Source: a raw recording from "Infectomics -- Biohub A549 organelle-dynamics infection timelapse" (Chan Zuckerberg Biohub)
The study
Live A549 human lung adenocarcinoma cells carrying fluorescent reporters are filmed on Mantis, a combined label-free and light-sheet microscope. The archive covers uninfected, Zika-infected and dengue-infected cells; with this marker there are 30 dengue fields and 6 uninfected fields.

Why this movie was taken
It is one of many fields in a collection on organelle dynamics during infection, not chosen for what it shows. The label is dengue virus, MOI 5. Left panel: fluorescence, green = SEC61B (endoplasmic reticulum), magenta = pAL40 (viral infection reporter). From general knowledge, not the record, such sensors are anchored in the ER and move into the nucleus once cut by the viral protease. Right panel: label-free phase of the same field, one plane. 67 frames, 30 min apart, from 3 h to 36 h after infection (taking the archive's time as the first frame); 0.227 µm per pixel. Fluorescence is a projection that may not span the cells' full depth, with gamma 0.7 and fixed contrast; bright parts can saturate. Bleaching, drift and focus are uncorrected. Comparison is limited: the uninfected fields are all in row C, which looks unlike row D for unrecorded reasons, and fields of one well can overlap.

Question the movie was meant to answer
Do the ER marker, the infection reporter and the cells' shape change over this period, and if so when and in which cells?

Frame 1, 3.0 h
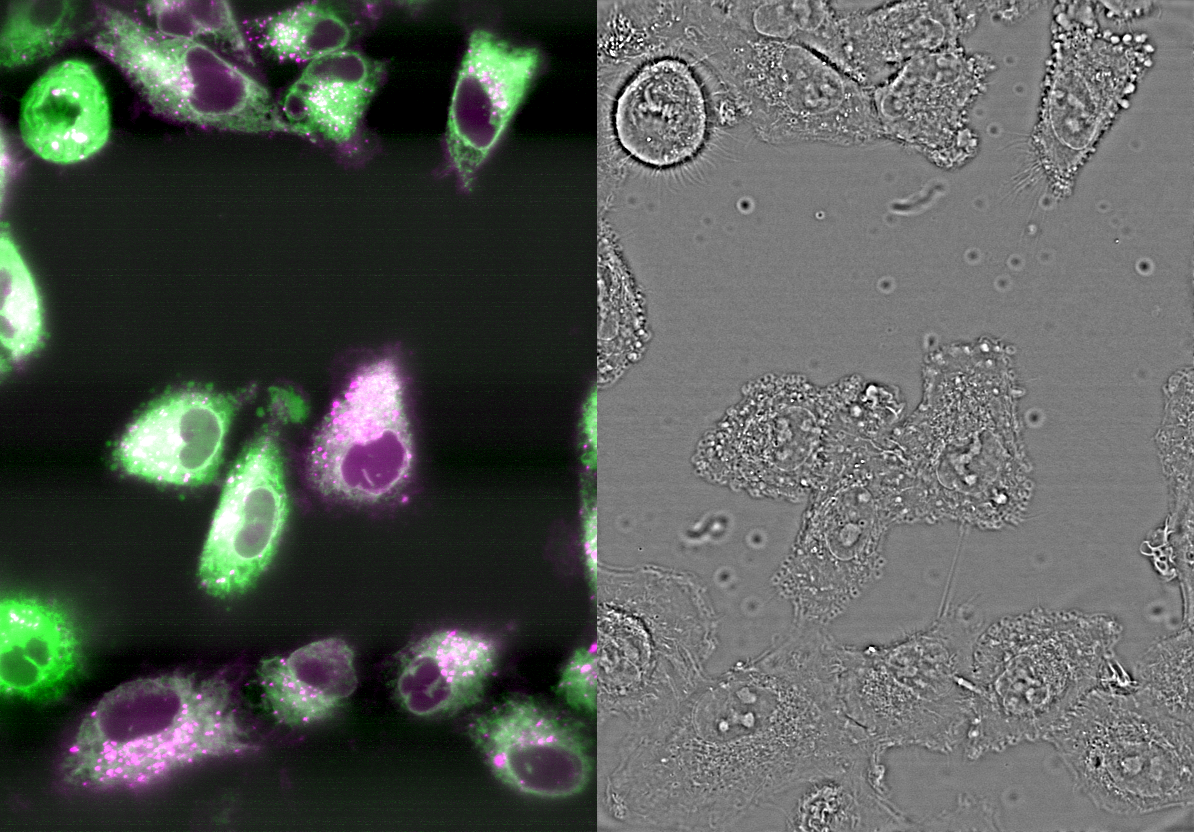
These A549 cells are lung epithelial tumour cells whose ER serves both as the secretory pathway's entry point and, in dengue infection, as the virus's workshop. SEC61B, a subunit of the translocon that passes new proteins into the ER, marks this membrane as a dense perinuclear network continuous with the nuclear envelope, seen as a rim around most nuclei. Dengue is known to translate its polyprotein at the ER and fold that membrane into replication sites; its NS2B-NS3 protease should cut the reporter free to enter the nucleus. The experiment therefore asks when, and in which cells, this happens.

At 3 h most cells are spread and attached, and their reporter is mainly in the cytoplasm, overlapping the ER and in bright puncta that may be lysosomes or aggregates. Nuclei carry only a weaker signal, clearest in the strongly expressing cell of the central group. So early after entry, this is more likely background cleavage, leaked reporter or out-of-focus light than protease activity. Expression of both markers varies widely, so each cell must be its own baseline. One cell has rounded up on retraction fibres, with ER excluded from its centre around a bar-like structure, so it is probably in mitosis. Several others already have beaded, blebby margins, which cannot yet be attributed to virus.

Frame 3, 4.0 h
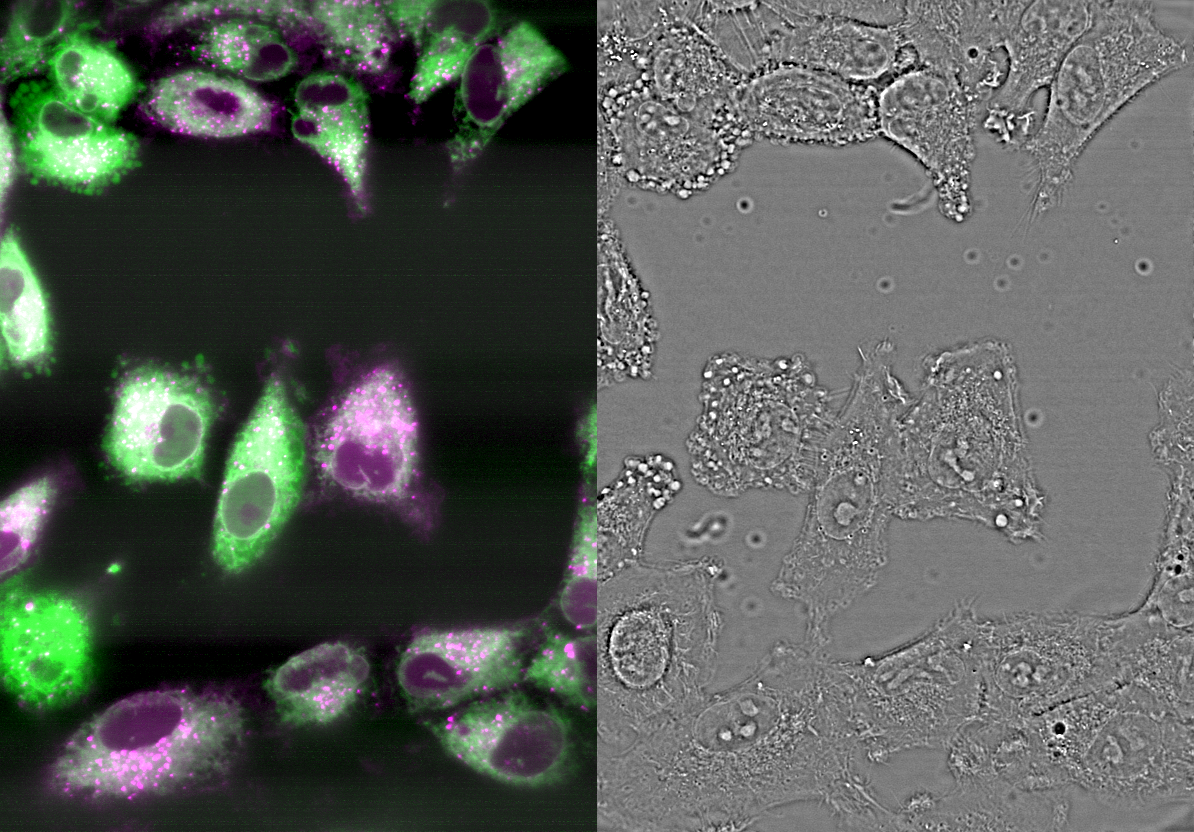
The bar-like structure was indeed a mitotic plate: by 3.5 h the rounded cell has become two adjoining daughters, each with a SEC61B-lined nucleus, so ER membrane has already re-enclosed the chromosomes. The daughters are flattening again, and their margins bleb heavily, as is common when cortical tension is still high after division. This cell therefore completed division despite exposure to virus, though its infection status is unknown.

Blebbing elsewhere comes and goes. The elongated cell near the upper group loses its beaded edge and draws out a thin tail as it moves, while the left cell of the central trio gains larger blebs. That reversibility suggests changing cortical contractility rather than cell death.

The reporter stays mainly in cytoplasm and puncta, with no clear nuclear gain, even in the strongly expressing central cell. SEC61B-positive lines within that cell's nucleus persist and are probably envelope folds. Viral protease activity is not yet detectable here.

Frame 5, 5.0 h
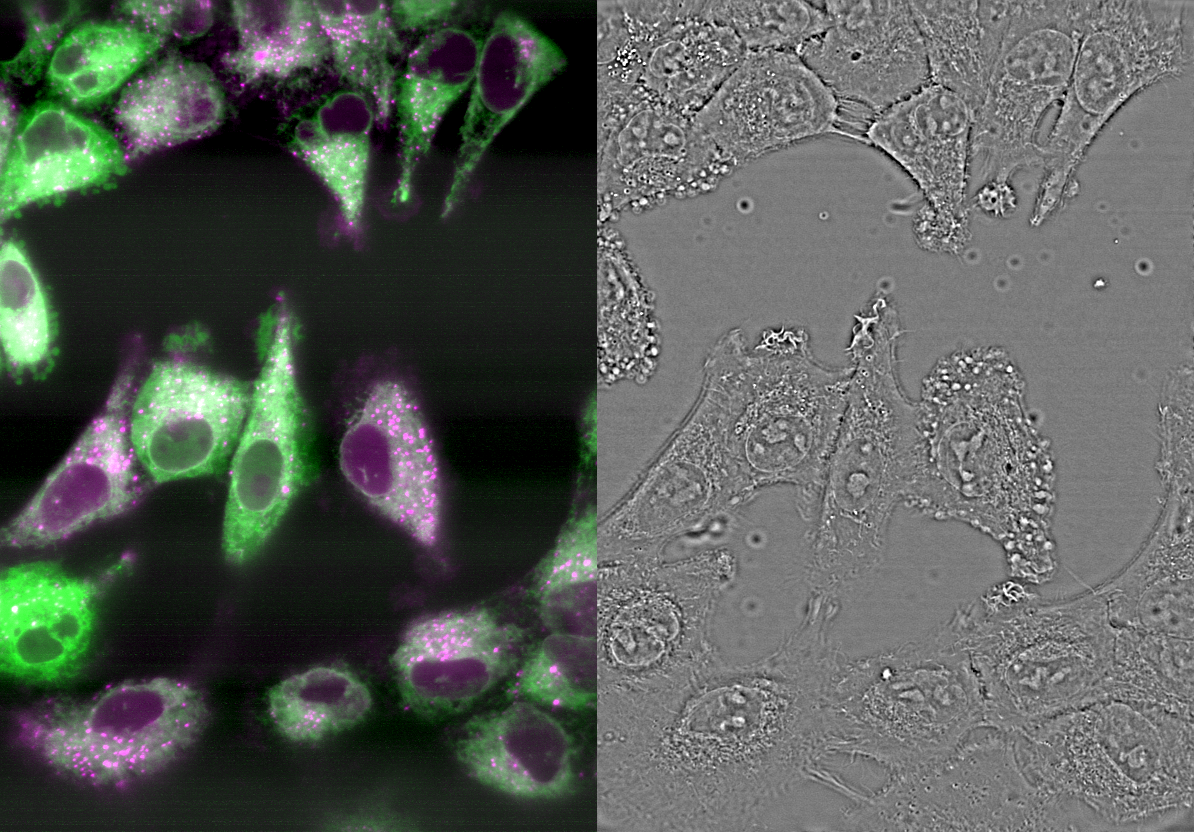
Cells are switching between contractile blebbing and protrusive spreading, each on its own schedule. The left cell of the central trio, heavily beaded at 4 h, is flat and smooth-edged by 4.5 h and carries a folded ruffle, probably actin-driven protrusion replacing pressure-driven blebs. The right cell does the opposite, narrowing and covering its outer flank with blebs by 5 h. This exchange within an hour strengthens the case for shifting cortical tension over progressive virus damage or death. A neighbour that was also blebbing spreads in and makes contact with the left cell, while in the upper group two cells pull apart, leaving thin membrane strands between them.

SEC61B still outlines intact nuclear envelopes, and the ER redistributes with cell shape, without a clear new aggregate. The right cell's puncta spread along its elongating body, so its dimmer perinuclear reporter haze is probably redistribution or flattening. No nucleus clearly gains reporter, so protease activity remains undetected.

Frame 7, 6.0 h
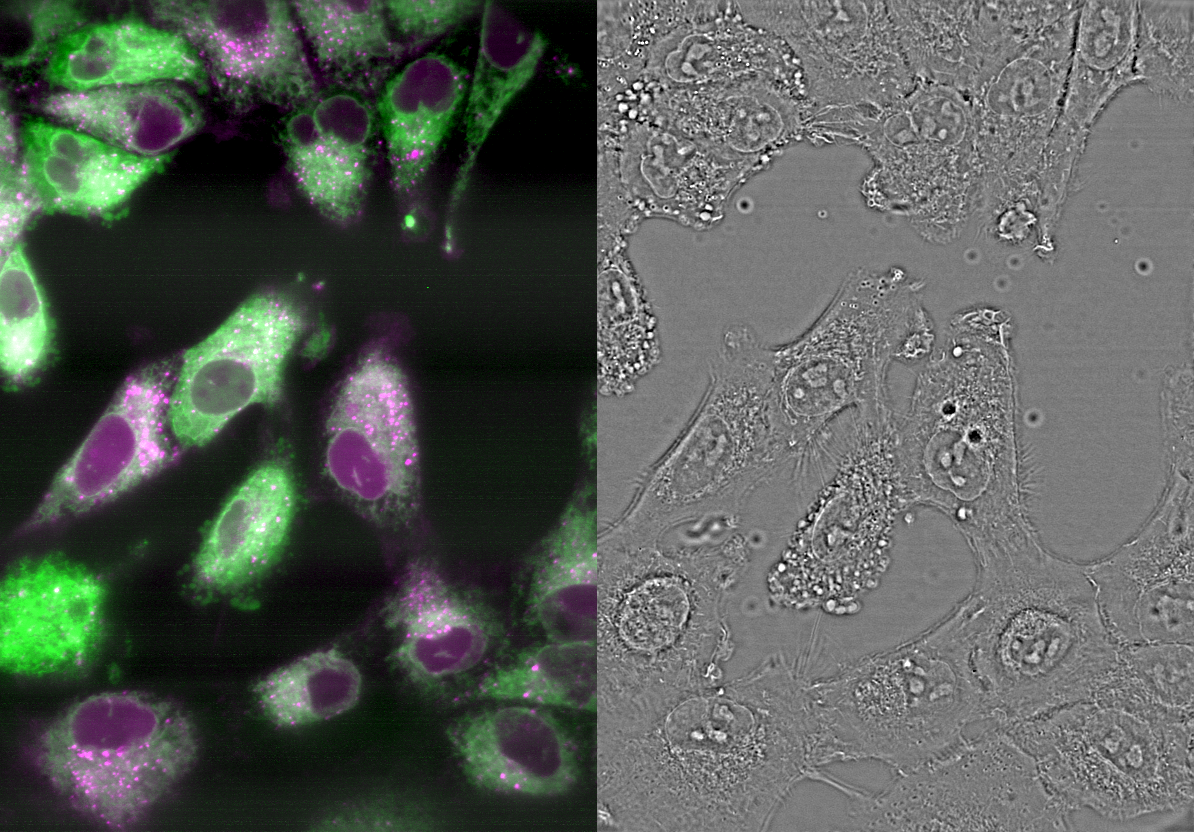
The central cells have again traded contraction for protrusion. The right cell loses its bleb-covered flank, smooths out and raises a ruffle at its far end, while the middle cell, still long and smooth at 5.5 h, shortens, blebs heavily and withdraws from both neighbours by 6 h. The left cell elongates into the vacated space. A switch this quick points to cortical contractility, and the right cell's recovery argues against its earlier blebbing having been death.

The right cell also acquires two round, phase-dark vacuoles, the first appearing at 5.5 h as a gap in the SEC61B network. They are probably macropinosomes taken in by ruffling, though swollen endosomes are possible.

In the brightest SEC61B cell, ER signal now covers the nucleus, whose boundary persists in phase, so thickening or focus is likelier than envelope breakdown. Reporter puncta gather beside some nuclei. The right cell's nuclear reporter looks slightly stronger, but its nucleus has changed shape too, so protease activity remains unproven.

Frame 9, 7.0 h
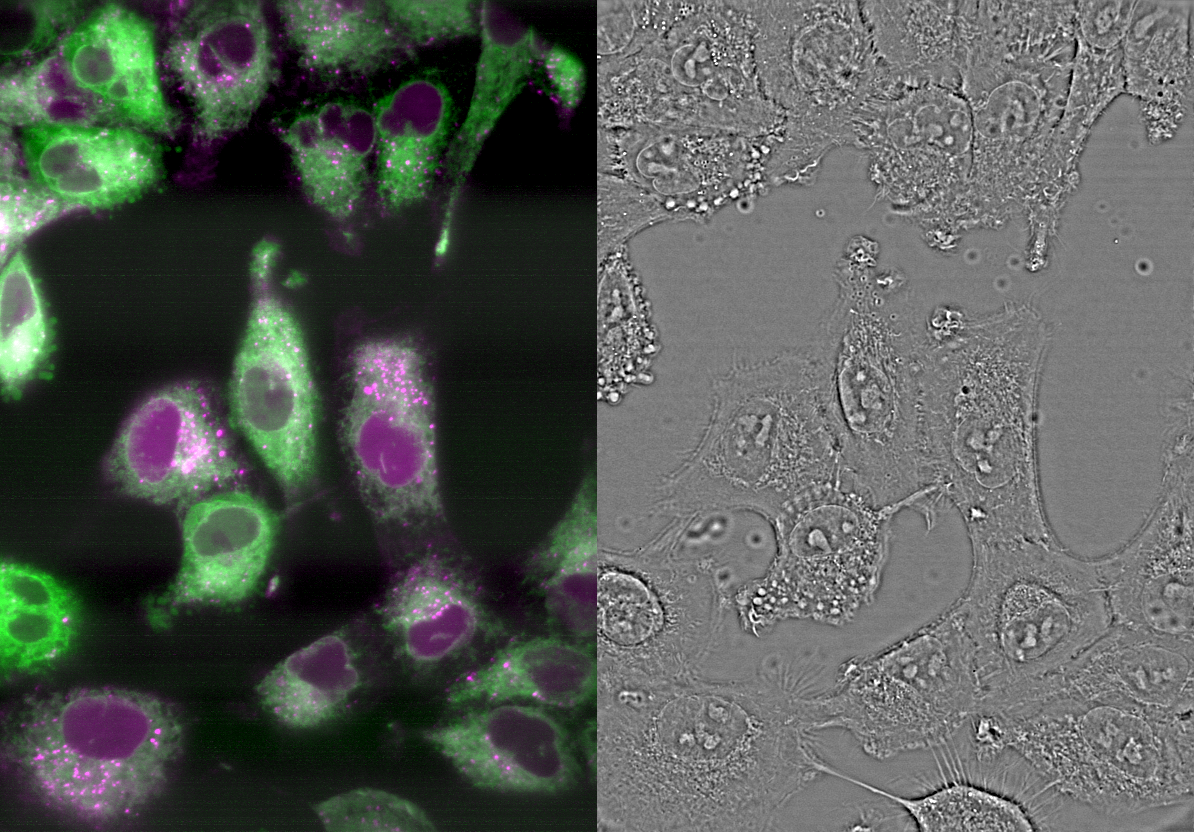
The middle central cell is recovering from its contraction. Its blebs enlarge at 6.5 h, some carrying SEC61B-positive ER, but by 7 h its upper side is flatter and extends a process toward the right cell, while blebs persist along its opposite flank. Re-spreading while still blebbing suggests regional differences in cortical contractility. The left cell shortens, then elongates, leaving an ER-containing tip on a narrow neck, probably a tethered tail.

The right cell's vacuoles shrink until only a small dark spot remains, as maturing macropinosomes would, though they could have moved out of the imaged plane. A cell below contracts abruptly after 6.5 h, leaving retraction fibres. This could be mitotic rounding or contraction; its nucleus is not visible.

The brightest cell's ER opens around two dark nuclear compartments, supporting thickening or focus over envelope breakdown. Puncta move toward the right cell's front, and reporter now begins to shift into its nucleus: the nuclear-to-cytoplasmic ratio goes from about 1.0 at 6 h to 1.5 at 7 h as the cytoplasm dims. The left cell's punctate neighbour begins the same shift, from about 0.9 to 1.2, while the middle and left cells stay near 1. Opposite changes in the two compartments suggest transfer off the ER, so this may be the first protease activity, though shape change could still contribute.

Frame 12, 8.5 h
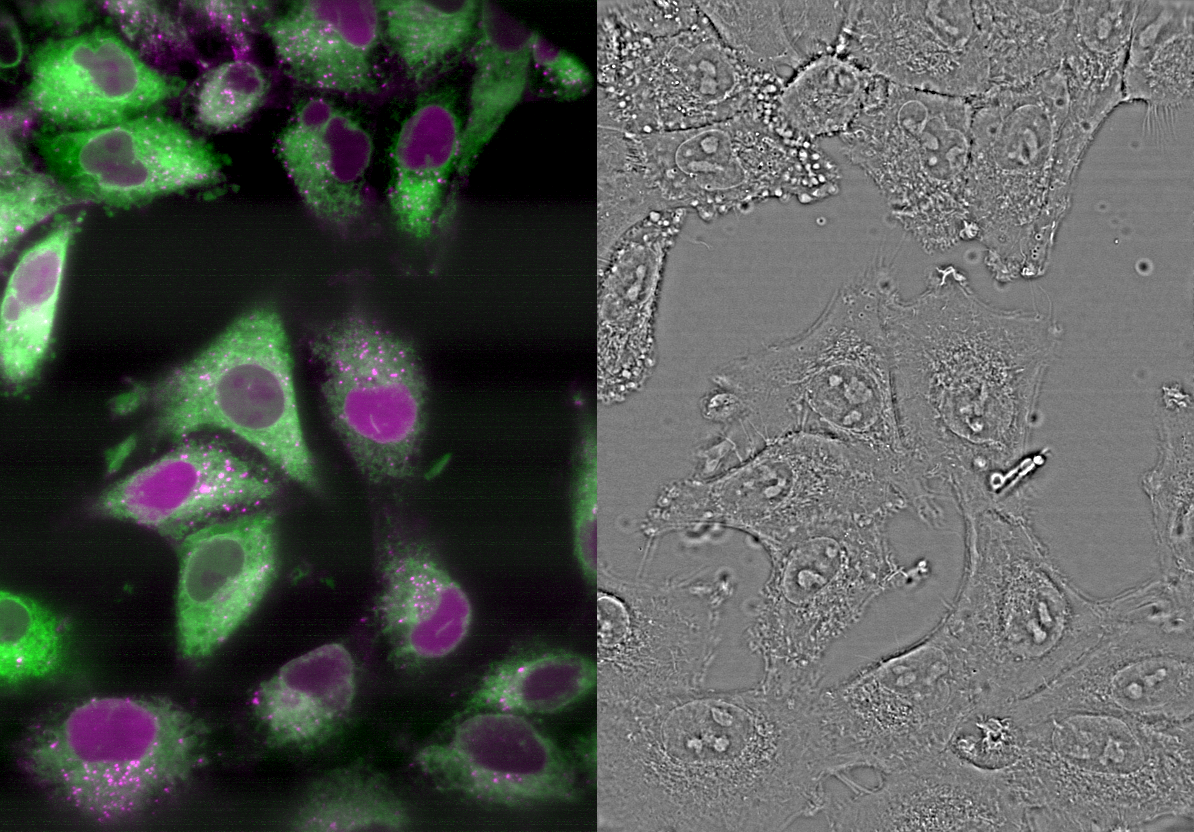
The central cells have moved from contraction into broad spreading. The middle cell loses its blebs by 7.5 h and flattens, completing its recovery. The left cell first stretches toward the upper group, then by 8.5 h fans into a triangle with its nucleus rounder and its ER spread thin. It probably gave up one axis of polarity for a broader lamella. SEC61B-positive fragments appear nearby at changing positions, probably shed pieces of cell.

An upper-group cell divides. At 7.5 h it is drawn in on retraction fibres with no nuclear outline, rod-like chromosomes in phase and its reporter puncta scattered throughout; at 8 h one round body lies in the field with another at its upper edge; by 8.5 h a smaller cell with a newly enclosed nucleus is spreading. The cell at the lower edge that contracted earlier is re-spreading by 7.5 h, but divisions here can finish within one interval and much of it is out of view, so mitosis remains possible.

Reporter continues to move into the right cell's nucleus, whose ratio to cytoplasm goes from 1.5 to 2.1, and faster into the punctate neighbour's, from 1.2 to 2.6. The left and middle cells' nuclei stay near 1 despite changing shape as much, so shape is an unlikely cause. Cleavage is now likely in these two cells; which protease does it is not shown.

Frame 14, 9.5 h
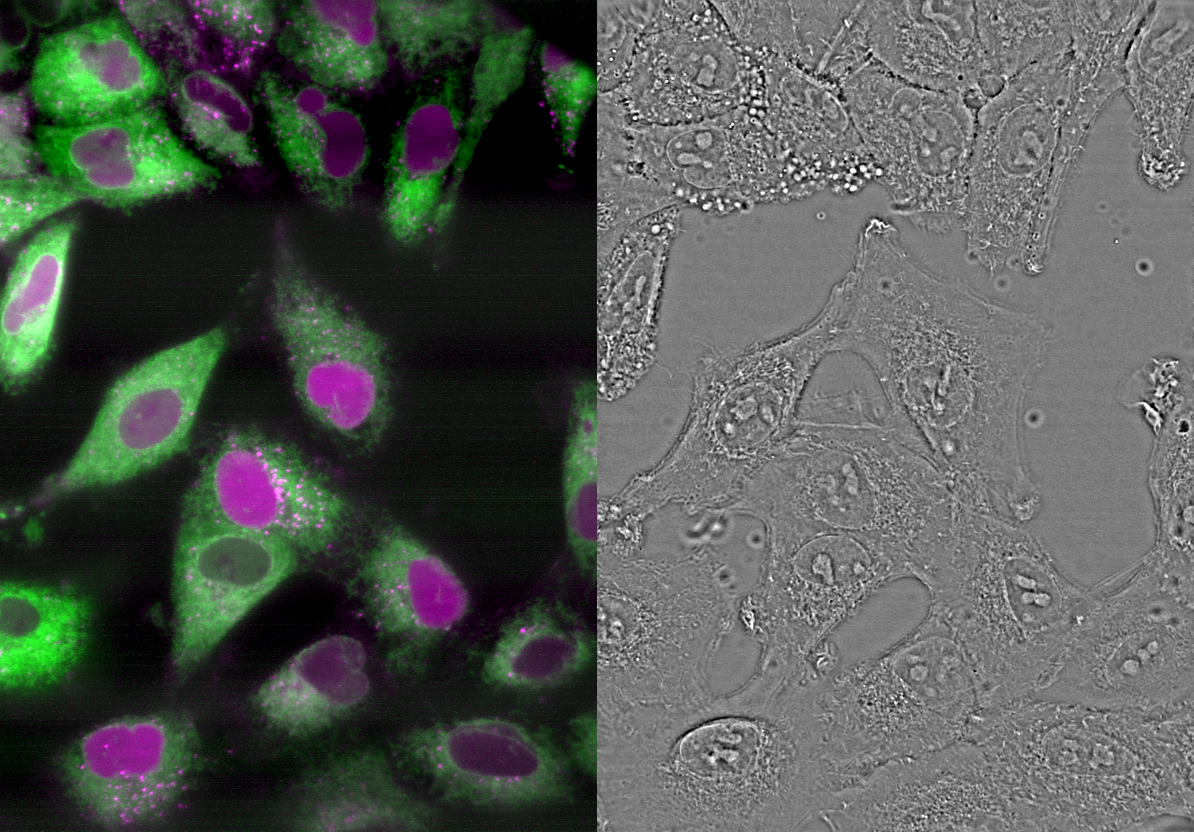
Reporter is now shifting into most of the tracked nuclei, each on its own schedule. Between 8.5 and 9.5 h the nuclear-to-cytoplasmic ratio goes from 2.1 to 3.9 in the right cell and from 2.6 to 3.4 in the punctate neighbour. In the strongly expressing cell at the bottom of the central area it rises from 1.2 to 2.6, and in the left cell from about 1.0 to 1.8. The middle cell, which touches the punctate neighbour, stays near 0.9; I will call it the dim-nucleus cell. Nuclei brighten while cytoplasm dims, which fits progressive cleavage rather than fixed expression differences. Viral protease is the likeliest cause, but infection is not shown directly.

The left central cell meanwhile replaces its broad lamella with a two-ended, migratory form. It narrows by 9 h, then becomes a spindle trailing a thin ER-containing tail, while a gap opens between it and the right cell. The punctate neighbour turns, with reporter puncta gathering beside its nucleus, probably around the centrosome if they are endolysosomes. The small daughter in the upper group flattens around a folded nucleus.

The bottom cell narrows after 9 h. Its nucleus becomes lobed and a strong phase edge forms beside it, suggesting local thickening; visible nucleoli argue against advanced mitosis. SEC61B shows no distinct ER reorganisation beyond shape changes.

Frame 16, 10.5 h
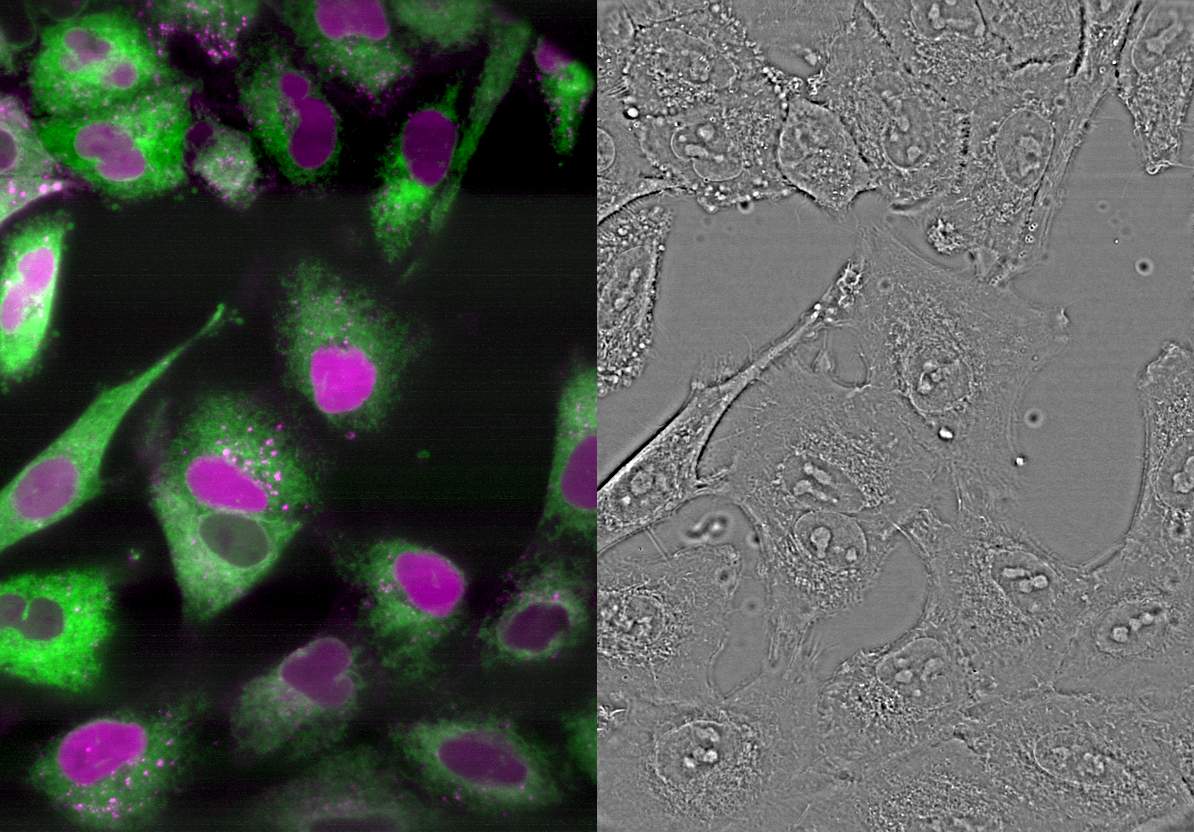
The left central cell has reversed its polarity. By 10 h the thin tail at its outer end has gone and that end is broad; by 10.5 h the cell body and nucleus have moved that way, while the opposite end is drawn into a long, SEC61B-filled tail still reaching toward the right cell. Probably the old rear became the front and the lingering adhesions now sit at the new rear, so what I called a trailing tail at 9.5 h did not mark a lasting rear.

The bottom cell's lobed nucleus smooths into an oval and its strong phase edge fades, so the thickening was reversible deformation, not mitosis. Blebs on the upper group's free margin largely disappear.

The punctate neighbour's nucleus turns and its puncta disperse from beside it. Reporter keeps draining into nuclei: from 9.5 to 10.5 h the nuclear-to-cytoplasmic ratio goes from 3.9 to about 7 in the right cell, 2.6 to 4.6 in the bottom cell and 1.8 to 2.4 in the left cell, with a smaller change in the punctate neighbour. The dim-nucleus cell touching it stays at 0.8. A contrast that widens within an hour argues for ongoing cleavage starting at different times, not long-standing cell differences; delayed infection of the dim-nucleus cell would explain it.

